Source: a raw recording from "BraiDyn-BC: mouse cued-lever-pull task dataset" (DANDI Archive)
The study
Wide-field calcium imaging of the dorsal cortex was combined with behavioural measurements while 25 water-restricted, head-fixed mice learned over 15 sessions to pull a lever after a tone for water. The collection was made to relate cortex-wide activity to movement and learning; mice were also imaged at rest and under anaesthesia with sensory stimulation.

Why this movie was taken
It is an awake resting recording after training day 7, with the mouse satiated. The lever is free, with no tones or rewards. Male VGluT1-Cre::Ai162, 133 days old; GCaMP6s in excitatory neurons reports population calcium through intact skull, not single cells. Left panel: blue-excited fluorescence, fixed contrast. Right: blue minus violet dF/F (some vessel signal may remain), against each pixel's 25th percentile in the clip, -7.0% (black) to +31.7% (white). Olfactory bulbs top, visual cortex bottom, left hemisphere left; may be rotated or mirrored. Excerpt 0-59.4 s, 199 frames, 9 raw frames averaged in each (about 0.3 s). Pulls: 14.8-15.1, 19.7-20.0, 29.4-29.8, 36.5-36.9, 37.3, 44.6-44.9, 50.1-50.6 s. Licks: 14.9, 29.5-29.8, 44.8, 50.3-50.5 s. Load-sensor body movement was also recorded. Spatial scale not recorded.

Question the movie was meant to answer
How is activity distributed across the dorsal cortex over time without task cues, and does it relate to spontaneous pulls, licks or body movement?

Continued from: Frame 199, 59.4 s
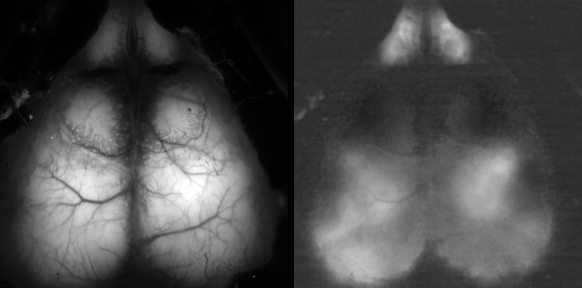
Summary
Excitatory neurons across the dorsal cortex work as linked bilateral networks, and GCaMP6s smooths their spiking into slower swells. The cortex moved repeatedly through a few states. At 0.0 s frontal and probable face areas were active while visual cortex was low, a pattern that recurred before most pulls but also faded without one (12.3, 54-56 s). Dorsal-wide activity then rose abruptly at 7.5, 14.7, 29.4, 36.6, 44.7, 50.4 and 58.5 s. After these bursts, activity usually passed from frontal to probable limb-trunk and whisker areas, then to visual cortex and the olfactory bulbs, within about one to two seconds. This handover was strongest at 36.6-38.7 s and ran in miniature after the weak rises at 19.8-20.7 and 57.0-57.6 s. Quiet or deeply low states followed (17.7, 31.5, 46.8 s). A posterior state followed only a weak widespread rise at 22.5-24.6 s, during the strongest body movement. Movement feedback, arousal and sniffing are my proposed drivers. Blood and movement signals probably exaggerate some peaks and troughs; some falls are faster than GCaMP6s alone should allow. The baseline is each place's lower quartile, so "below baseline" means the bottom of its range, not proven inhibition.

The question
The movie answers most of it. Without task cues, activity is distributed in recurring bilateral patterns: frontal-lateral (0.0 s), dorsal-wide (15.0, 45.0 s), somatosensory (37.5 s), posterior (46.2 s) and quiet (17.7 s). Body movement is the best match. Across the 2 s load-sensor averages, calcium in the bulbs, somatosensory and visual cortex rises with movement (correlations 0.84-0.89), while frontal calcium does not (0.05). Every dorsal-wide burst fell where movement averaged 1.2-3.0 times the session mean, including those at 7.5 and 58.5 s without pulls or licks. The frontal-lateral state usually held when movement was slight (0.3-0.5). All seven pulls began with raised frontal activity, the fifth while it was declining, but frontal cortex is raised about half the time, so this is weak evidence for preparation. The second pull came with little body movement (0.5) and evoked only a small response. All four lick episodes accompanied dorsal-wide bursts, but the fourth pull (36.6 s) did so without licking. One minute and 2 s averages cannot establish order or cause, and part of the correlation may be movement or blood, since vessels and debris also follow movement.

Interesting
First, frontal cortex and the rest of the dorsal cortex seem to follow different variables. Frontal and face areas were active in still periods (26-28, 34-36, 42-44 s), whereas somatosensory and visual cortex and the bulbs followed body movement. The same split appears in one other resting mouse and in one of two task recordings of this mouse, but is weaker in the other two recordings I compared. Facial movement too light for the load sensor could drive the frontal state. I am fairly sure of the split, less of the cause. Facial video with continuous load traces would test it.

Second, the olfactory bulbs usually peaked about 0.3 s after somatosensory cortex, often as frontal cortex fell (16.2, 30.6, 45.9 s). They lagged by 0.3-0.6 s in all four other recordings. Sniffing with or after movement could explain this. I am confident of the timing, but not the cause. Breathing recordings with nostril block, and a calcium-independent control fluorophore, would test it.

Third, the somatosensory stage often formed a band in the left hemisphere but a rounder patch in the right, with and without pulls (8.1, 37.5, 59.4 s). At that stage the left lateral band averaged about 1.3 times the right. A weaker left bias (1.1-1.2 times) remained in two task sessions of this mouse, while another resting mouse was brighter laterally on the right. Posture, whisking or uneven skull clarity could cause this. The main patches themselves were equal on both sides although the lever is trained with the right forelimb, which points to whole-body movement rather than one limb. Mapping each limb and whisker pad, with bilateral video, would test it.

